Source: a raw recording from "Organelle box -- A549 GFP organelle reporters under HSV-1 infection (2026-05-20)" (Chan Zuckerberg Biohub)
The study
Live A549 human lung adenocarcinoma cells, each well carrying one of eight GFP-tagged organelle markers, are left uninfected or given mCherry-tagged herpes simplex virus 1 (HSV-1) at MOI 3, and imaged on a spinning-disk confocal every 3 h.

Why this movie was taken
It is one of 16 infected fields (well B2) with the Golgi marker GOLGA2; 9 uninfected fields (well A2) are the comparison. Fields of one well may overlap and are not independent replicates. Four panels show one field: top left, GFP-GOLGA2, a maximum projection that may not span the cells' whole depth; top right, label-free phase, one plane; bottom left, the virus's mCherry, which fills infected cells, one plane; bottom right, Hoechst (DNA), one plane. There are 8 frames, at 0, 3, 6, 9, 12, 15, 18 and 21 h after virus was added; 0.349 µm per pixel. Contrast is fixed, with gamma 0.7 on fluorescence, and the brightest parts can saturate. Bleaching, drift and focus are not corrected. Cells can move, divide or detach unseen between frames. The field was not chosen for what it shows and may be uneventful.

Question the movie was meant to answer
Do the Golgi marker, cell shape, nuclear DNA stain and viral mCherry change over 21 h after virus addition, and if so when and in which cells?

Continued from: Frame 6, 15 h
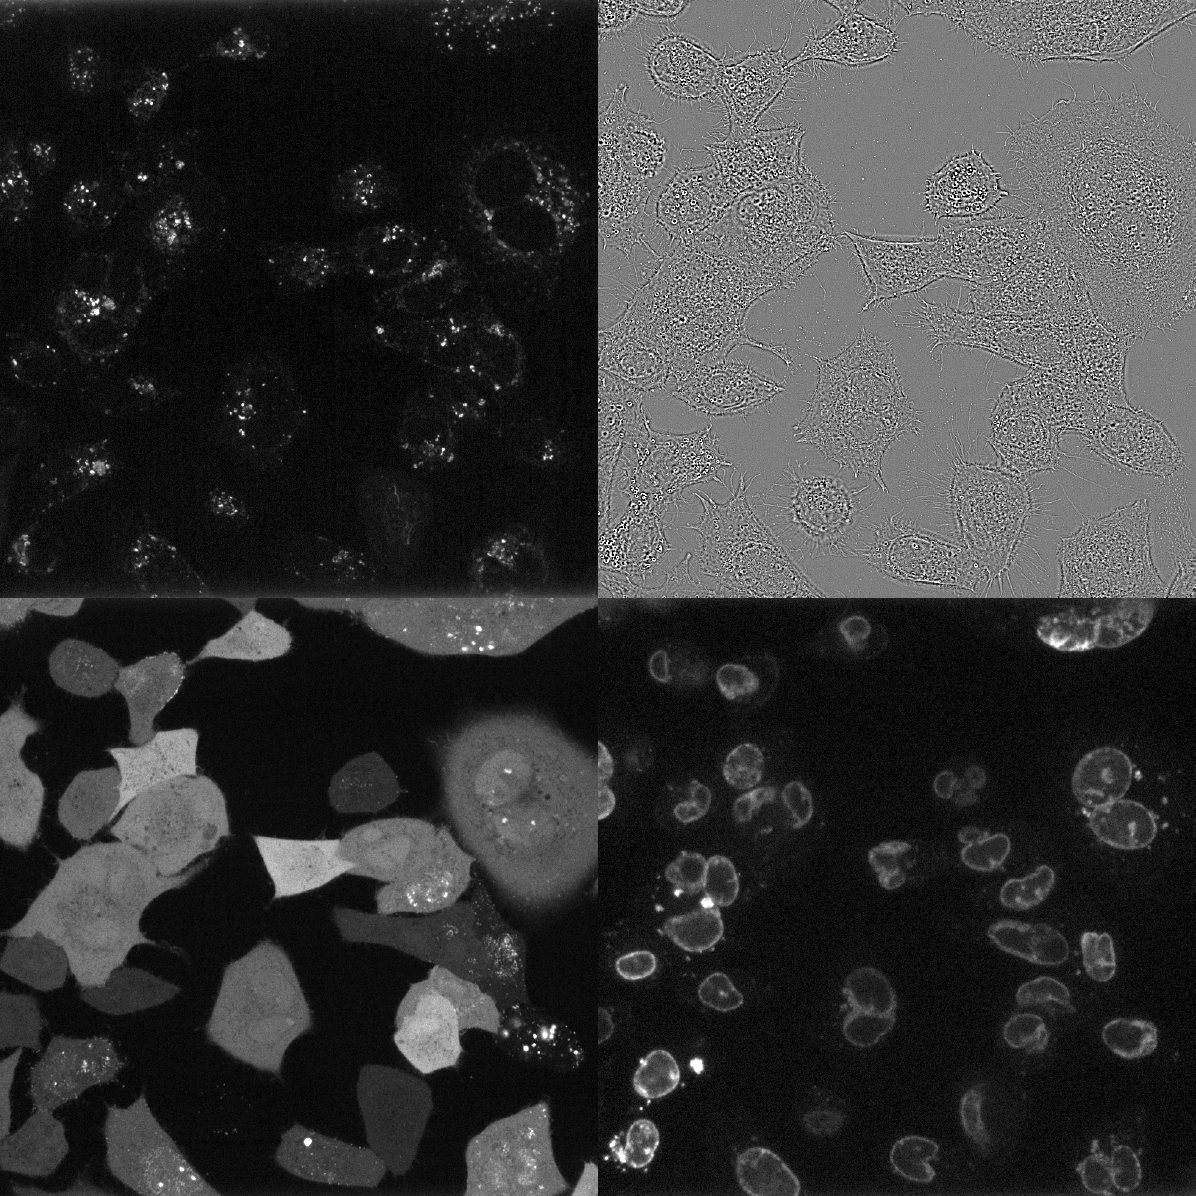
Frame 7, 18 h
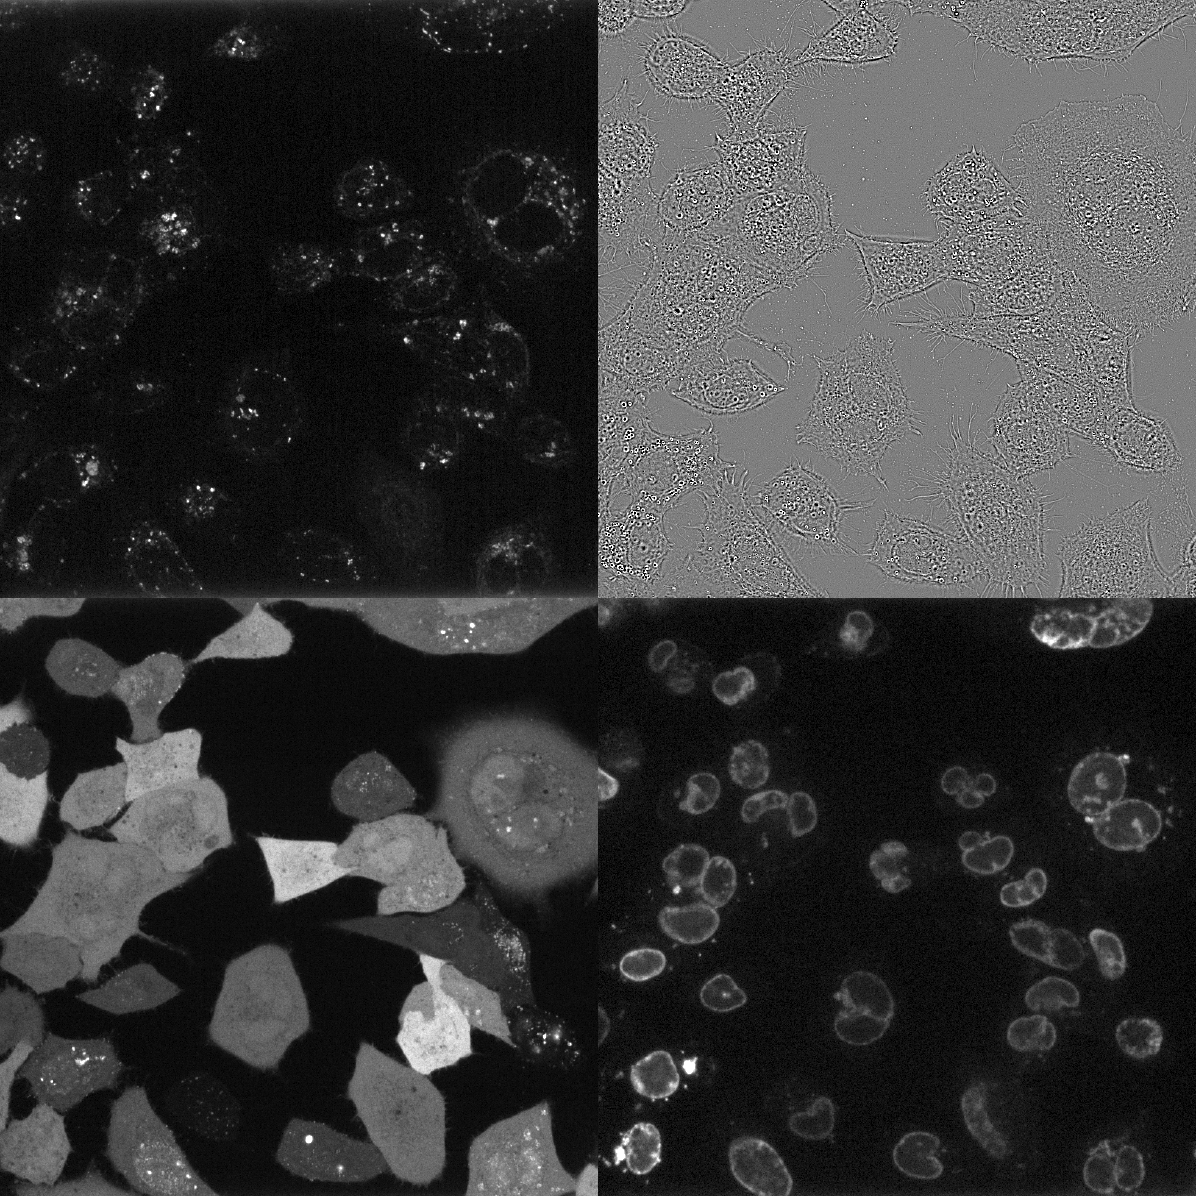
HSV-1 expression has now reached essentially every cell in view, and infection is deepening without visible lysis. The last clear holdout, the rounded cell near the lower edge, has just gained faint diffuse mCherry, along with more of the cytoplasmic puncta that were barely visible at 15 h. It has also flattened again, and its nucleus, now in focus, is a Hoechst-rimmed crescent. The isolated cell below the upper gap likewise re-spread, reaching the giant cell as its mCherry rose and puncta appeared. Rounding here is therefore reversible, more like transient loss of adhesion or contraction than committed death. The formerly fibre-fringed cell has brightened and lengthened too.

Golgi dispersal continues in the large, strongly positive cell: its remaining GOLGA2 clumps have faded into scattered puncta. Breakup or out-of-plane spread could contribute; bleaching is a weaker explanation, since GOLGA2 in uninfected cells stays about as bright.

The mCherry foci over the nucleus of the fused pair beside the giant have become weaker, so my suggestion of growing replication or assembly sites loses support; redistribution or a focus shift could explain it. The pair's mCherry stays level, with no border returning. Rimmed, dark-centred nuclei persist, consistent with sustained chromatin displacement.

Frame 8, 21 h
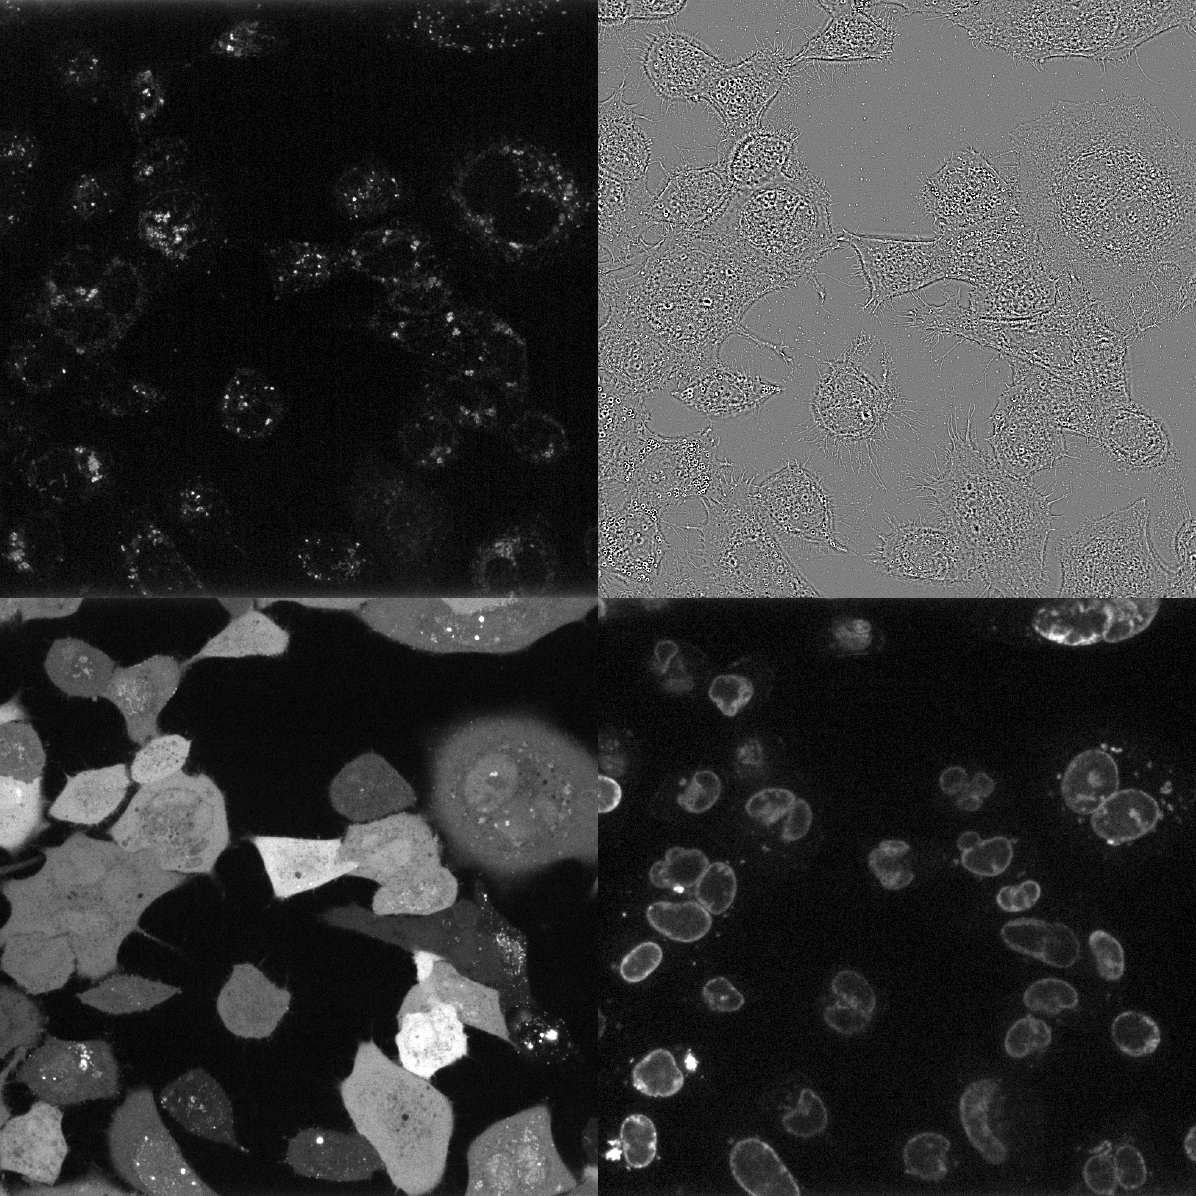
Late in infection, several strongly HSV-1-positive cells are losing their spread shape. The isolated cell mid-field has contracted to less than half its area, from about 1130 to 510 µm², leaving a fringe of retraction fibres; its central group of GOLGA2 clumps has broken up, and fragments now lie scattered out to the rim of the smaller cell. A bright four-cornered cell in the upper left cluster has shrunk to a small oval. Weakened adhesion or stronger actomyosin contraction could cause this. Both keep their mCherry, so their membranes are probably still intact, and given the earlier re-spreading, contraction need not mean death.

The oval cell's larger neighbour holds more mCherry-excluding spots, probably vacuoles or swollen endosomes; the oval cell keeps those it had. The last holdout has brightened and gained puncta, confirming viral reporter expression there. mCherry foci are clearer in the rounded cell at the upper left, but they lie largely between the lobes of its nucleus, so they may not be nuclear, and the identity of such foci stays open.

Golgi fragments and Hoechst-rimmed nuclei persist, with no compact ribbon clearly rebuilt. By 21 h nearly all cells remain attached, without visible widespread lysis.

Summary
HSV-1 spread its gene expression through this A549 sheet asynchronously while cell shape, nucleus and Golgi were reorganised. At 0 h most cells had a compact juxtanuclear GOLGA2 ribbon and no mCherry. Two cells were clearly positive by 3 h, with the giant binucleate cell just above background; at least ten were positive by 6 h, most by 12 h and nearly all by 15–18 h. Staggered entry, differing cell permissiveness or secondary spread could explain the lag; onsets differing by more than 3 h are known even at MOI 5 (PMC5671993).

Many cells narrowed and retracted between 3 and 6 h, some before mCherry was detectable. From 6 h, and widely by 12 h, nuclei showed a Hoechst rim around a darker interior, consistent with replication compartments displacing host chromatin. GOLGA2 ribbons broke into clumps and then puncta, from 3–6 h in the first cells and by about 12 h in most; loss of microtubule anchoring or remodelling of membranes for virion assembly are possible causes. Some infected cells probably fused. Some rounded cells re-spread by 18 h, whereas others contracted by 21 h. Most cells stayed attached, without visible widespread lysis.

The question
All four readouts changed. mCherry onset is clearest: 3 h in two upper-edge cells and faintly in the giant, then most cells by 12 h. Retraction is prominent at 6 h, including in mCherry-negative cells. Rimmed nuclei are clear at 6 h in the first positives and common at 12–21 h. Large GOLGA2 pieces (above about 18 µm²) fell from 31 to 8 by 9 h and 2 by 12 h, though the large multinucleate cell held its cluster until about 15 h.

Two uninfected fields behave differently: their cells spread, divide and close the gaps, keep compact Golgi at steady brightness and show no widespread Hoechst rims, while two other infected fields repeat the retraction and Golgi loss. General imaging stress or bleaching is therefore an unlikely cause of retraction or GOLGA2 loss, although one well per condition leaves well effects possible. Hoechst dims in uninfected cells too, by about half as much over the first 3 h, so its fading is only partly attributable. Sequence within each cell is resolved only to 3 h, and pre-existing lobed nuclei and loose Golgi limit attribution.

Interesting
1. Cells probably fused at two sites: by 6 h one evenly filled outline held at least three nuclei around a pooled Golgi, and between 12 and 15 h two cells beside the giant lost their border as their unequal mCherry levelled. Wild-type HSV-1 rarely fuses cells, but syncytial variants do (PMC5962101). Moderate to high confidence for the pair, moderate for the first; test with a membrane marker, faster imaging and mixed-colour cells.

2. The giant binucleate cell's nuclei were separate until 6 h and touched from 9 h; their profiles nearly doubled, from about 210 to over 350 µm² each, with GOLGA2 encircling them. Expanding replication compartments might swell nuclei and displace Golgi membranes; nuclear volume also rises by 12 h in infected Vero cells (PMC6832731). One plane leaves volume unmeasured; test with z-stacks, ICP8 staining and a viral polymerase inhibitor.

3. One cell at the lower right carries bright mCherry puncta from 9 h but only weak diffuse signal to 21 h, unlike its filled neighbours. Its nucleus became rimmed by 9 h, which favours its own infection over mere uptake of debris. The pattern is clear, its meaning uncertain; test with ICP4, capsid and LAMP1 staining. More broadly, shape, Golgi state and reporter level are poorly coupled from cell to cell.

